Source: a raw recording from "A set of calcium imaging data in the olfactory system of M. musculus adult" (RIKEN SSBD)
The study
Two-photon GCaMP imaging in living adult mice of sensory neurons, their axon terminals in glomeruli, and mitral/tufted cells, comparing activity during nasal airflow and during odors at several dilutions.

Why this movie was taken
It is one recording of many, not chosen for what it shows. The mouse is tracheotomized, with artificial sniffing, one cycle per 0.6 s (inferred). GCaMP3 reports calcium in mitral/tufted cells, inferred to be dendrites in glomeruli. Odor: valeraldehyde 1:100 (inferred from a file label) for 12 s; onset at about 55 s is inferred, so offset would be near 67 s. The meaning of "10" in the file name is unclear. Both panels show the same 306 x 24 µm strip, 0.66 µm per displayed pixel. Top: fluorescence, lightly smoothed. Bottom: dF/F against the mean of 48-53 s, blurred by 4 µm: black no change, red +30%, yellow +80%, white +150% or more, blue -25%, cyan -50%. The 288 frames are 0.097 s apart, each the mean of 3 scans, covering 48.0-75.9 s of 81 s. Motion, bleaching and detector offset are uncorrected; a single narrow plane is seen.

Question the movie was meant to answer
Does fluorescence in this strip change around the odor period or with sniffing, and if so where, when and in which direction?

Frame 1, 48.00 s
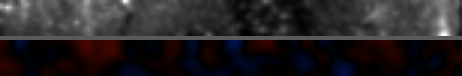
Mitral and tufted cells, the output neurons of the olfactory bulb, are at rest here between odors, while artificial sniffing presumably keeps drawing air through the nose. Each cell normally sends an apical dendrite into one glomerulus, where its tuft receives glutamate from sensory axons that share one odorant receptor. Calcium enters the tuft through glutamate receptors and voltage-gated channels. GCaMP3 reports it quickly on the way up and more slowly on the way down: in beating heart cells its signal rose in about 60 ms and decayed in about 0.2 s (PMC4630588), so it can follow single sniffs, blurred. Local interneurons inhibit both the axon terminals and the tufts, so an odor can raise calcium in some glomeruli and lower it in others. Because sensory neurons also respond to airflow, partly by sensing pressure (PMC7378796), sniffing alone can drive the network.

The diffuse, textured GCaMP3 signal fits dendritic neuropil, probably from several glomeruli. The dim, speckled stretch past the middle may be a gap between glomeruli or a vessel's shadow, and the few bright spots could be thick dendrites or small somata cut by the plane.

Calcium sits close to its baseline mean: departures are small, patchy and of both signs. The broadest rise, in neuropil toward one end, is well below 30% and could be spontaneous or sniff-locked activity, or noise; one frame cannot tell. Valeraldehyde, expected near 55 s, will test which tufts it excites or suppresses.

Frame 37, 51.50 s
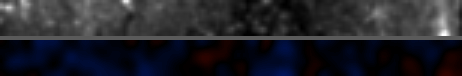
One group of mitral/tufted tufts is already following the sniff before any odor. In the neuropil from one end of the strip to a narrow dark profile, calcium signal rises and falls by about 6% either side of its mean, peaking near 48.7, 49.4, 49.9, 50.5 and 51.1 s, or every 0.6 s. That is the period of the artificial sniff, so the small rise at 48 s and the slight dip at 51.5 s are phases of one rhythm rather than separate bursts or inhibition.

The likely drive is airflow itself. Sensory neurons that feel pressure, or that catch traces of ambient odor, would release glutamate onto these tufts at each inhalation, and the tufts would clear much of the calcium before the next. The rest of the strip follows far more weakly: neuropil beyond the dim gap swings by only about 1% in the same phase, and the adjoining stretch by about 1% in nearly the opposite phase. Such differences between neighbours suggest separate glomeruli with unequal sensitivity to airflow.

The bright dendrite-like profiles hold their positions, so sideways movement does not explain the rhythm, although a small rhythmic change of focus is not excluded.

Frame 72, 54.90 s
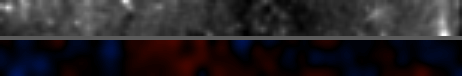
The tufts keep cycling with the sniff, and nothing yet looks like an odor response, as expected if valeraldehyde arrives only at about 55 s. In the first group, calcium signal continues to swing by about 6% either side of its mean, with peaks at 51.7, 52.3, 52.9, 53.5, 54.1 and 54.7 s and lows in between. The broad dips near 52.0 and 53.3 s are simply low phases, and the mean does not drift. This regularity fits steady airflow-driven input rather than spontaneous bursts.

The adjoining stretch, toward the dim gap, swings by only 1-2%, tending to be high when the first group is low, as at 52.0 s. Its slightly raised moments at 53.7 and 54.9 s, about 4%, belong to this weak rhythm and its noise, so they are not evidence of odor onset. Neuropil beyond the gap also follows weakly, in step with the first group.

The boundary between the first group and its neighbour lies at the narrow dark profile, which suggests two glomeruli whose tufts receive sensory input of different strength or timing. Tissue moves sideways by less than 0.1 µm at the sniff period, too little to produce swings of this size and shape, though focus change remains possible.

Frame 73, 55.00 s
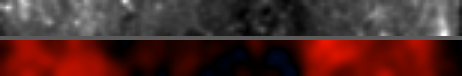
Two separate groups of mitral/tufted tufts probably begin responding to valeraldehyde here. Between one frame and the next, about 0.1 s, calcium signal averaged over each group rises by 17-20% both in the first group, which followed the sniff before, and in a stretch beyond the dim gap. The adjoining stretch between them stays near its mean, as does the gap. The dendrite-like profiles barely move, so neither a brightness change across the field nor a large shift explains this pattern.

The active stretches are about 65 and 85 µm long with fairly sharp borders. In an adult mouse bulb the median glomerulus has an effective diameter of about 78 µm (PMC12686850), so each stretch fits roughly one glomerulus cut by the plane. Their joint start suggests a shared drive, probably one inhalation delivering odor to sensory axons that release glutamate onto both sets of tufts.

The first group now stands at nearly three times its usual sniff swing, and the stretch beyond the gap, which hardly followed airflow, rises far above its own. An unusually strong sniff remains possible until the rise persists or repeats.

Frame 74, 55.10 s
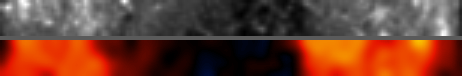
The two groups of mitral/tufted tufts are being driven harder. Within another 0.1 s, mean calcium signal roughly doubles, from about 17% to 37% above baseline in the first group and from 18% to 44% in the group beyond the gap, where the most active parts exceed 55%. These are far above the 6% sniff swings seen before odor, which makes airflow alone unlikely and valeraldehyde much more likely, though repetition on later sniffs would settle it.

Both responses grow in place: their borders hardly advance, and the neuropil between them stays near its mean. Such confinement fits input through separate glomeruli rather than calcium or transmitter spreading through the tissue. Within each group the rise is broad, as expected if many tufts share the same sensory axons; in other work, dendritic glutamate release and gap junctions also help synchronize them. The weak negative patches in the middle match earlier flicker, so they do not show inhibition. The two groups start within one frame of each other, so any difference in their latency on this first sniff is smaller than about 0.1 s.

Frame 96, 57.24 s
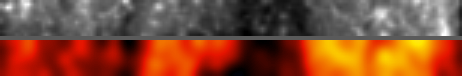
Valeraldehyde now drives three groups of mitral/tufted tufts, each sniff adding a pulse of calcium. Beyond the gap the signal peaks near 59% above baseline at 55.3 s, then about 84% at 55.8, 56.4 and 57.0 s, and falls to 41-55% between. Three equal peaks 0.6 s apart, repeated with the sniff, make a single airflow burst unlikely and fit fresh odor reaching the sensory axons at each inhalation.

The first group builds over two sniffs to about 60%, and above 75% at its far end, then weakens with each one: its peaks fall to 45% by 56.9 s, and it stands near 22% at 57.24 s, close to a low phase. Receptor adaptation, presynaptic inhibition of sensory axons or inhibition of the tufts could cause this.

The neuropil between them was late rather than unresponsive. It starts about 0.4 s after the others, reaches only 20% on the first sniff, then peaks at about 46% at 56.1 and 56.75 s, when the outer groups are near their lows. Later sensory input is a good candidate: in other work, inhalation-linked glutamate release onto these dendrites began about 0.2 to 0.45 s after inhalation, depending on glomerulus and odorant (PMC8059884). Lateral inhibition could also delay it. The gap changes little.

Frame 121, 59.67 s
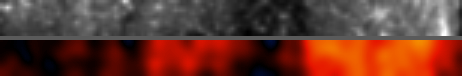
The tufts adapt to the continuing odor at different rates while each sniff still drives them. Averaged over whole cycles, the first group falls furthest, from about 30% above baseline near 57 s to 12% by 59.5 s; the middle group drops from about 32% to 19%, almost all of it by 58.3 s; and the group beyond the gap only from about 66% to 53%. The moment at 59.67 s is near a low phase of the outer groups, so the first group's 4% there understates its mean.

The sniff pulses remain large. The outer groups peak together at about 57.6, 58.2, 58.8 and 59.4 s, swinging by roughly 25 points beyond the gap and 15-20 points in the first group, while the middle group is high near their lows. The rhythm therefore persists as the mean response declines.

The first group does not fade as one unit: its far end loses half its signal within about 1.2 s, whereas a strip beside the middle group, weaker at first, holds near 24% until about 58.4 s. Its tufts, or two neighbouring glomeruli, may adapt separately. Receptor adaptation is a plausible cause throughout, because glutamate release onto these dendrites often declines over repeated inhalations (PMC8059884), but inhibition is not excluded. The small negative patches in the gap are flicker.

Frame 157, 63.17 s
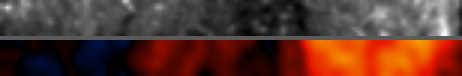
The tufts beyond the gap keep much of their response while the other two groups lose most of their mean elevation, so odor is probably still arriving and the larger losses are local to those glomeruli. Over whole cycles, calcium signal beyond the gap eases from about 53% to 45% above baseline, a slow adaptation. The middle group holds near 18% until about 61 s, then falls to 10-11% by 62.4 s. Its later fall than the first group's fits separate adaptation of its sensory axons, or inhibition building up in its own circuit.

The first group's mean declines from about 12% to zero, but its sniff rhythm does not disappear. It still peaks every 0.6 s, from 20% at 59.96 s to 6% at 62.97 s, with lows moving from about zero to 8% below baseline. The patchy dips are therefore low phases around a mean that has returned to its pre-odor level, not active suppression. This swing is about the size of the one that airflow produced before odor, which suggests that sniffing still drives these tufts after the odor-specific part has faded.

Beyond the gap the signal also pulses at each sniff, by roughly 20-25 points, so the steady response there is an average of strong cycles.

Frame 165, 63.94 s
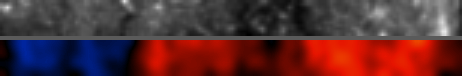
The tufts pass through one full sniff cycle, with the outer two groups opposite in phase to the middle one. Calcium signal beyond the gap rises from a low of about 29% above baseline at 63.36 s to 52% at 63.55 s, then returns to 29% by 63.94 s. The first group moves with it, from 8% below baseline to 7% above and back to 9% below, while the middle group falls from about 16% to 6% and recovers to 19%. Low points about 0.6 s apart match the sniff.

Each inhalation probably excites the outer tufts first, with later input or lateral inhibition placing the middle group about half a cycle behind. The same opposition was present very weakly before odor, so it looks like a standing property of the circuit or its sensory input that odor amplifies. Falling by almost half in 0.4 s is within reach of GCaMP3, which decayed in about 0.2 s in beating heart cells (PMC4630588).

Rhythmic focus shift could contribute, but probably little. Beyond the gap the swing is now some eight times larger than before odor, whereas resting brightness has risen by less than half, and the tissue does not move sideways in step with the sniff by more than about 0.1 µm.

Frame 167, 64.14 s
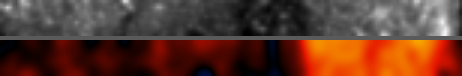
The outer two tuft groups enter the next upswing of their sniff-locked rhythm. Calcium signal beyond the gap climbs from about 29% to 47% above baseline in 0.2 s, and the first group recovers from about 9% below baseline to 7% above it. The middle group falls again, from about 19% to 9%. This returns close to the 63.55 s pattern about 0.6 s later, so the cycle repeats at the expected sniff period.

The first group swings almost as much as the group beyond the gap, although its mean response has faded. Its swing, about 16 points from low to high, is only slightly larger than the 12 points or so it showed before odor. The simplest reading is that airflow at each inhalation still excites its tufts, while adaptation or inhibition has removed the part added by valeraldehyde. Beyond the gap, where airflow alone produced almost no swing, the pulses must depend mainly on odor carried by each sniff.

Opposite changes in the middle rule out a uniform brightness change.

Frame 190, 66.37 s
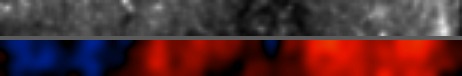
The three tuft groups have settled into a steady rhythm under the continuing odor, with little further adaptation and no sign yet of odor offset. Beyond the gap, calcium signal peaks at 50-53% above baseline near 64.2, 64.8, 65.4 and 66.0 s and falls to 26-29% at 64.5, 65.1, 65.8 and 66.4 s; its cycle mean slips only from about 41% to 39%. The first group swings with it, from about 7% above baseline to 7% below around a mean near zero, while the middle group does the reverse, between roughly 5% and 15%.

Lows come every 0.6 s and are nearly identical, so the falling signal at 66.37 s is a sniff phase, not the response ending. Sensory drive, adaptation and local inhibition have probably reached balance.

The first group's peaks fall about 0.1 s earlier in the sniff than they did before odor. Valeraldehyde may therefore still shift the timing of these tufts although it no longer raises their mean, for example through earlier odor-driven input on top of airflow. A small bright profile in the middle group brightens with that group's own phase, as an active process would, so it need not mark a focus shift.

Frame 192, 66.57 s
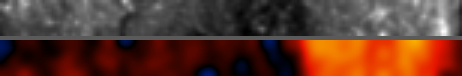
The outer two tuft groups begin another sniff-locked upswing, so odor drive is still reaching the tufts beyond the gap just before the expected offset. Their calcium signal climbs in two even steps of about 11 points, from 26% to 47% above baseline in 0.2 s, with the border against the gap unchanged. The first group rises from about 7% below baseline to 7% above. The middle group falls from about 15% to 7%.

This nearly repeats the upswing ending at 64.14 s, four cycles of about 0.61 s earlier, with no loss of amplitude. The rise is less than half as fast as at odor onset, so GCaMP3 could easily report it. The middle group's loss of about half its signal in 0.2 s is also compatible with GCaMP3, which releases calcium with a time constant near 0.2 s at body temperature in purified form (PMC4630588). Calcium clearance between two pulses of input can therefore explain the fall.

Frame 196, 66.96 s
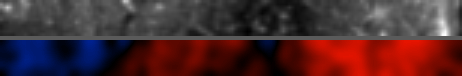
The outer two tuft groups pass through the falling half of their sniff-locked cycle while the middle group rises again. Calcium signal beyond the gap holds near 46% above baseline until 66.66 s, then drops to about 24% by 66.96 s. The first group goes from about 3% above baseline to 7% below, with its core about 12% below, up to the narrow dark profile. The middle group climbs from about 4% to 10%, less than the 15% it reached one cycle earlier.

This low comes about 0.6 s after the one at 66.37 s, so it fits the rhythm. It is only slightly deeper beyond the gap, and the strength of the next upswing will show whether odor drive is ending. Losing about half the signal in 0.3 s is what pumps clearing calcium and GCaMP3 releasing it would allow between two inhalations.

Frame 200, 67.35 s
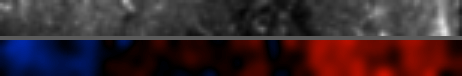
The tufts beyond the gap miss their expected sniff-locked upswing, the first sign that valeraldehyde drive is ending, close to the inferred 67 s offset. Earlier cycles predict a high phase near 67.2 s at about 50% above baseline. Instead, the calcium signal levels off at about 25% until 67.15 s, then slips to 16% by 67.35 s. With little new glutamate input, pumps probably clear calcium from the tufts while GCaMP3 releases it.

The first group recovers only from 9% to 5% below baseline when it should have swung to about 7% above, and is back at 7% below by 67.35 s. The side nearest the middle group recovers most. The middle group falls from about 10% to 2%, passing through what would be its low phase, so its own offset is not yet clear.

Both outer groups weaken on the same sniff, which points to a change in what that sniff carried. Loss of odor explains the group beyond the gap, which hardly followed airflow before. The first group did follow airflow, so its weak upswing needs something more, such as adapted sensory axons or a brief change in the airflow itself. One missed cycle cannot separate these.

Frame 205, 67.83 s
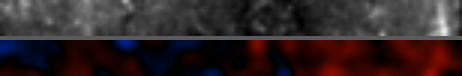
The tufts beyond the gap and in the middle group continue returning toward baseline, which strengthens the case that valeraldehyde drive has ended. Beyond the gap, calcium signal falls from 16% to about 8% above baseline by 67.64 s and then levels off. Its earlier 20-point upswing, due again near 67.8 s, does not reappear. The middle group settles at zero and misses its own expected high phase near 67.5 s. Calcium clearance and GCaMP3 unbinding probably account for this tail.

The first group behaves differently. It sinks to about 11% below baseline at 67.54 s, then recovers within 0.3 s to baseline, slightly above on the side nearest the middle group. That is close to its usual swing and timing, so these tufts again follow a sniff without odor, as they did before 55 s. Airflow-driven input is the likely cause. It also shows that the sniffing continues, so the missing pulses beyond the gap reflect lost odor rather than lost airflow.

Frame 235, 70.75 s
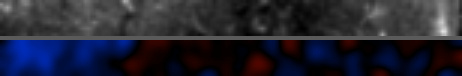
The tufts beyond the gap finish returning to rest, so their valeraldehyde response is essentially over about 2 s after the inferred offset. Calcium signal there falls from about 7% above baseline to 2% by 68.8 s, and is at or just below zero from 69.3 s. No 20-point upswing returns. This slow tail fits calcium clearance, GCaMP3 unbinding and perhaps odor lingering in the nose, and argues against permanent bleaching or lasting damage. The middle group stays within a few percent of baseline.

The first group changes in two steps. Its sniff swings weaken first: peaks of 3% and 5% at 67.9 and 68.5 s give way to fluctuations of about 2%, while its mean stays near baseline until about 69.6 s. The mean then sinks to 5% below at 70.2 s and 10% below by 70.75 s, as far as the narrow dark profile. Starting almost 3 s after offset, this second fall is too late to be calcium clearing from the odor response. It is also not a low phase, since it spans about two sniffs. Loss of airflow-driven input through adapted sensory axons is plausible, as is delayed inhibition; slow focus change is a further possibility.

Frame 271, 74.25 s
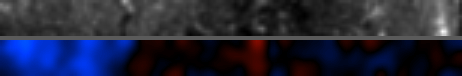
The tufts of the first group settle into a sustained calcium deficit after the odor, while the other two groups stay near rest. Mean calcium signal there deepens from about 10% below baseline at 70.75 s to 14% by 71.2 s, then holds at 13-18% below, with the darkest parts near 25%, still ending at the narrow dark profile. The low phases before odor reached only about 7% and lasted a fraction of a second.

The sniff rhythm nearly disappears with it. These tufts now swing by only 1-2% either side of the mean, against about 6% before odor. A lower mean with smaller pulses is what one would expect if ongoing airflow-driven glutamate release helps set this glomerulus's resting calcium and that release has dropped. Adapted sensory axons fit well, because in other work suppressed calcium in these cells was nearly always accompanied by suppressed glutamate input (PMC8059884); lingering inhibition remains possible.

The middle group and the tufts beyond the gap lie within a few percent of baseline. General bleaching should not be this local. Nearly every part of the first group dims, whereas a shift of the tissue would brighten some processes and dim others, so movement alone is a poor explanation. A small profile in the gap stays slightly raised, hinting at some slow drift.

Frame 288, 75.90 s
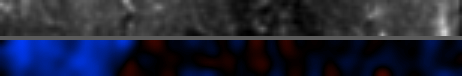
The first tuft group stays in its calcium deficit to the end, about 9 s after the inferred odor offset, and swings weakly within it. The mean signal is lowest, about 15-18% below baseline, near 74.25, 74.8, 75.3 and 75.9 s, and eases to 11-13% below between them. This fits the 0.6 s sniff at about a third of its strength before odor. Airflow-driven input probably still reaches these tufts but weakly, and their mean stays lowered by adapted sensory axons or lingering inhibition. Slow focus drift is less likely to weaken the rhythm and the mean together in one group only.

The middle group and the tufts beyond the gap stay within a few percent of baseline, so their excitation has ended. The gap's small raised profile, beside a ring that could be a small soma, weakens by 75.90 s.

Overall, valeraldehyde probably excited three glomeruli with different time courses, and only the first ended well below its starting level.

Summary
Mitral and tufted cells collect odor signals through apical tufts, where sensory axons sharing one receptor release glutamate and interneurons inhibit both partners. GCaMP3 reports the resulting calcium, fast enough to follow single sniffs. From 48 to 54.9 s one tuft group already followed the 0.6 s sniff, swinging about 6% either side of its mean, while the others swung by only 1-2%. At 55.0 s, near the inferred valeraldehyde onset, calcium rose together in that group and in a stretch beyond the dim gap, probably different glomeruli, reaching about 37-44% above baseline by 55.1 s. The neuropil between them followed about 0.4 s later.

The first group peaked near 60% at 55.3-55.8 s, and its cycle mean returned to baseline by about 62.5 s, though it kept pulsing with each sniff. The middle group peaked near 46%, weakened by 58.3 s and again between 61 and 62.4 s. The tufts beyond the gap peaked near 84% and stayed elevated, swinging between about 27% and 50% in the later odor period. After 66.66 s they missed their next upswing and reached baseline by about 69.3 s. The first group's rhythm faded after the odor, and from about 70 s its mean fell to 13-18% below its starting level. Adaptation and local inhibition could explain these differences, but neither was measured.

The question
Yes, on both counts. Around the odor period fluorescence rises in the two outer groups at 55.0-55.1 s and later in the middle one, the gap changes little, and the response beyond the gap lasts until about 67 s (compare 55.10, 64.14 and 67.35 s). One decrease appears: the first group, from about 70 s to the end (75.90 s).

With sniffing, fluorescence changes every 0.6 s before, during and, more weakly, after odor. The first group shows it best without odor; beyond the gap it grows about tenfold during odor. The outer groups peak together and the middle group roughly half a cycle away. Three other recordings of the same strip show the same periods, phases, onset delay and late deficit. No sniff record is available, but the period matches the inferred pump cycle, sideways movement in step with it is below about 0.1 µm, and focus shift alone should not grow tenfold with odor. Sniff-driven calcium is therefore very likely.

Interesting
1. The first group is driven by airflow alone, adapts to odor within a few seconds, and ends in a deficit that starts about 3 s after odor. The deficit recurs in all four recordings, beginning at roughly 70-73 s, and is gone at the start of the next, so bleaching and chance drift are unlikely. Its weakened sniff rhythm suggests that sensory axons have become less responsive to airflow; lingering inhibition is possible. I am confident of the deficit, moderately so of reduced input. Blank trials, imaging of the axon terminals and longer recordings would test it.

2. The middle group starts about 0.4 s late and swings nearly opposite to its neighbours, weakly so even before odor. Later sensory input is a good candidate, since inhalation-linked glutamate release differs in latency between glomeruli (PMC8059884); lateral inhibition could also act. I am confident of the delay and the opposite phase, not of the cause. Varying the sniff rate and imaging sensory terminals would help.

3. Odor moves the first group's peak about 0.1 s earlier in the sniff, and this lasts after its mean response has faded. Timing could therefore carry odor information that the mean no longer does. The shift recurs in the other recordings, but GCaMP3 blurs timing, so a faster indicator or voltage imaging with a recorded sniff should test it.

4. The tufts beyond the gap hold their response while the other two fade, suggesting glomerulus-specific adaptation. Imaging axon terminals and tufts together, across dilutions and with GABA-B receptors blocked, could separate receptor adaptation, presynaptic inhibition and tuft inhibition.

